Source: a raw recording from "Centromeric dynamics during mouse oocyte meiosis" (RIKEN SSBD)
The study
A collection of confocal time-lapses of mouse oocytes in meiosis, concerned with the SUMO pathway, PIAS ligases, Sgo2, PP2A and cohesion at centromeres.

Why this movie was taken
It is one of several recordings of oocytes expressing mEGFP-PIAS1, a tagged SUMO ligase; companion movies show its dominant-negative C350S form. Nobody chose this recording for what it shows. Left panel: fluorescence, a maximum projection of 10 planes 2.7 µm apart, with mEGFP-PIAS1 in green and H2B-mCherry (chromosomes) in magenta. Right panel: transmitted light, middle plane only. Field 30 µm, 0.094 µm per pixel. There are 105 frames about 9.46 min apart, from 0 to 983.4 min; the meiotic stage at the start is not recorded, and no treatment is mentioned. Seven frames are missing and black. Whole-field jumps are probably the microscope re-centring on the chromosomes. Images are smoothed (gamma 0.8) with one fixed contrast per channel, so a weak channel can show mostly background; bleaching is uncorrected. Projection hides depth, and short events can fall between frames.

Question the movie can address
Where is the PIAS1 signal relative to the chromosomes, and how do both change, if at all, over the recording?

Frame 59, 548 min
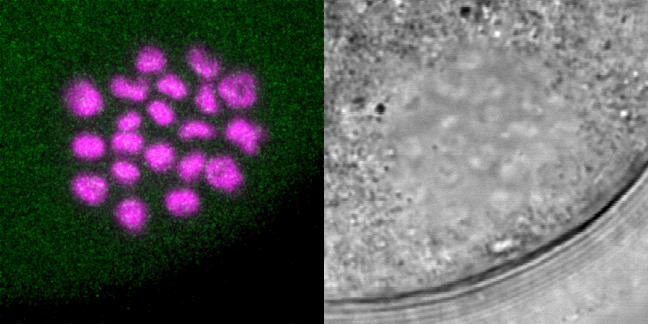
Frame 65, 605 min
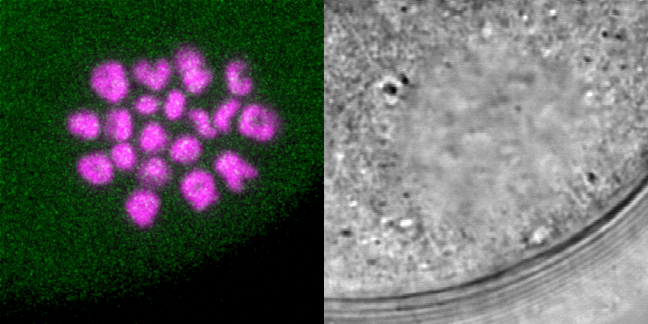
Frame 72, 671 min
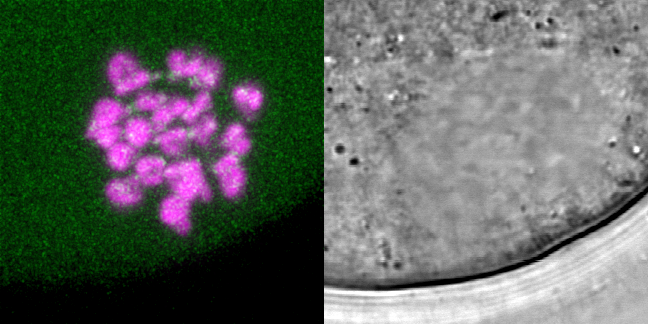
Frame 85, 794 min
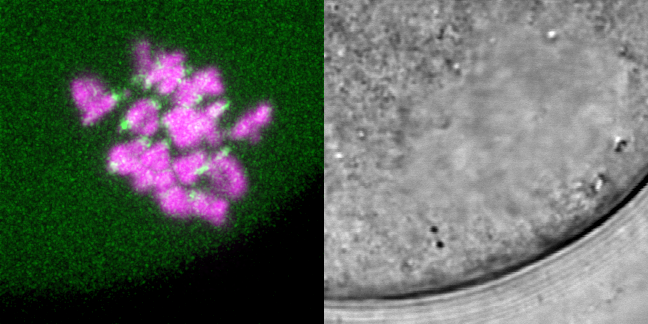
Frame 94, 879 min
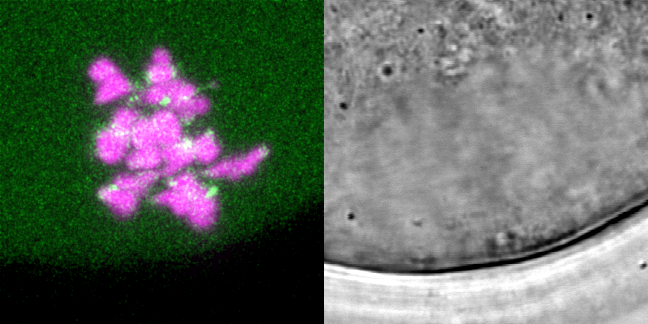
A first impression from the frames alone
PIAS1 forms strands and beads outside H2B-rich chromatin, some bridging neighbouring bodies. Seen: faint strands in gaps at 671 min, elongated patches with a largely shared slant at 756 min, and a beaded strand between the V-shaped body and the set at 813 min. An unbiased coating of chromosomes would not put much signal where H2B is weak. Inference: these could be pericentromeric chromatin stretched thin, expanded kinetochore material, PIAS1 on kinetochore fibres, or links between pericentromeres of different chromosomes. The shared slant favours load along spindle fibres over randomly placed aggregates, but projection could make two foci at different depths look like one strand.

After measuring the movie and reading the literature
PIAS1 marks strands between undivided egg-cell chromosomes
In two of four mouse egg cells carrying a normal tagged SUMO ligase, both of which had not divided by the end of recording, the tag lit up strands beyond the chromosomes, and in one cell a strand ended in a small bead of chromosomal material, which suggests, without proof, that chromosome ends were being stretched.

The tests that would identify these strands could not be run: there are no centromere, satellite or microtubule labels, no single planes, no bleed-through calibration and no matched arrest without PIAS1.

What is seen is an undivided oocyte (L7) whose PIAS1 gathers late into bright patches, faint at frame 72 and plain by 74-81, some jutting into gaps with little H2B. Well outside the H2B mask the signal is small and intermittent: none in sampled frames 20-70, 2.24 um2 at frame 87, near zero again by 100. A strand joins the V-shaped body to the set in projection at frames 86 and 87 over 1.0-1.7 um, but its path was picked for its green and the control lines were not.

The shared slant is real. It also matches the bivalents and the transmitted-light texture, so it does not favour spindle-fibre loading, the first reader's hint.

The best clue to identity comes from another oocyte, L1. One thread there lengthens from 4.8 to 8.0 um, and in 7 of 7 measured frames red rises at its tip, with a red/green ratio 2.7 to 41 times that of the thread. The bead is therefore unlikely to be bleed-through; the faint red along the thread might be. The thread lies 16-31 deg off the transmitted-light texture, which counts against simple alignment with the spindle. A whole body in L1 also moves 10 um away and returns by frame 90, but its green trail is broken and shifts in angle, so a tether is not shown.

L7 gives weaker support. H2B beads stand out at 9 of 9 chosen sites, yet green is clearly raised at only 3 of 9, and red on the strand is below flank in one of two frames.

I favour chromatin drawn from chromosome ends and marked by PIAS1: about 65% for the L1 thread, 50% for the L7 strands. That the ends are pericentromeric, and that microtubules pull them, is inference. Maximum projection with planes 2.7 um apart could make separate foci look like an L7 strand or break a continuous one; smoothing could add to this. It is an unlikely source of a thread recurring in seven L1 frames.

Strands occur in 2 of 4 wild-type oocytes, both undivided. The 2 that divided show no long threads in the frames viewed, though L17 has short spikes and many missing frames. The dominant-negative form does not load, so its 0 of 2 is uninformative.

The nearest opened paper shows spindle pulling turning weakened human centromeres into DNA threads (PMC6599003). PIAS1 on such structures in oocytes is what remains; cause is untested.

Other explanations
Probabilities are for L7; about 8% is left for causes not listed.
1. Expanded kinetochore or corona material without DNA: about 15%. For: position at chromosome tips; red not raised on the frame-86 strand. Against: H2B bead at the L1 thread tip, and a thread up to 8 um.
2. PIAS1 on kinetochore fibres: about 7%. For: L7 slant matches the transmitted-light texture; a midzone-like green body in L4 and L17 shows non-chromatin binding at anaphase. Against: strands are few and discrete; the L1 thread is 16-31 deg off the texture.
3. True links between chromosomes or homologues: about 12%. For: the L1 outlier leaves, trailing green, and returns. Against: the trail is broken (up to 5.5 um), its angle varies, and it is absent at frames 90-91.
4. Projection of separate foci: about 8% for L7 as a whole and higher for any single strand; small for the L1 thread, which recurs in 7 measured frames.
5. Overexpression, light damage or long culture: a possible cause of any stretching, not an alternative to it. Not excluded, as there is no control.

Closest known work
Nearest: PMC6599003 (passages opened). In human mitotic cells without PLK1 activity, bipolar spindle pulling turns centromeric chromatin into DNA threads and ruptures it. Same: threads drawn from chromosomes before anaphase. Differs: mitosis, PLK1 loss, centromere and PICH/BLM/RPA labels that prove identity. Left as new: PIAS1 on thread-like structures in undivided mouse oocytes, if they are the same kind of thread.
PMC12373852 (passages opened): CDK1 and PLK1 restrain the BLM complex and so protect centromeres in human cells. No PIAS1 in the passages read.
PMC9194678 (passages opened): SUMO at pericentromeric heterochromatin of mouse oocytes, and PML with SUMO around chromosomes after meiotic resumption. No threads or PIAS1 in the passages read.
PMC1762334 (abstract only): PIAS-gamma loss blocks sister separation in human cells. PMC2567865 (abstract only): excess Sgo1 keeps homologues together in mouse oocytes.

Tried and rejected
Bead counts as a genotype test: rejected, as the detector also fires on fragments in L4 after division and in the dominant-negative movies around frames 51-54. Continuous tether in L1: rejected for its breaks. Slant as evidence for spindle-fibre loading: rejected, since H2B has the same slant in L7. L1 thread as parallel to the transmitted-light texture: rejected, 16-31 deg off. Plate normal as spindle axis: not used where the plate is nearly round. Outside-mask area in L17 (9.35 um2 at frame 54): not counted as strands, since the midzone-like body lies there. Absence in dominant-negative movies: not evidence, as the marker does not load.

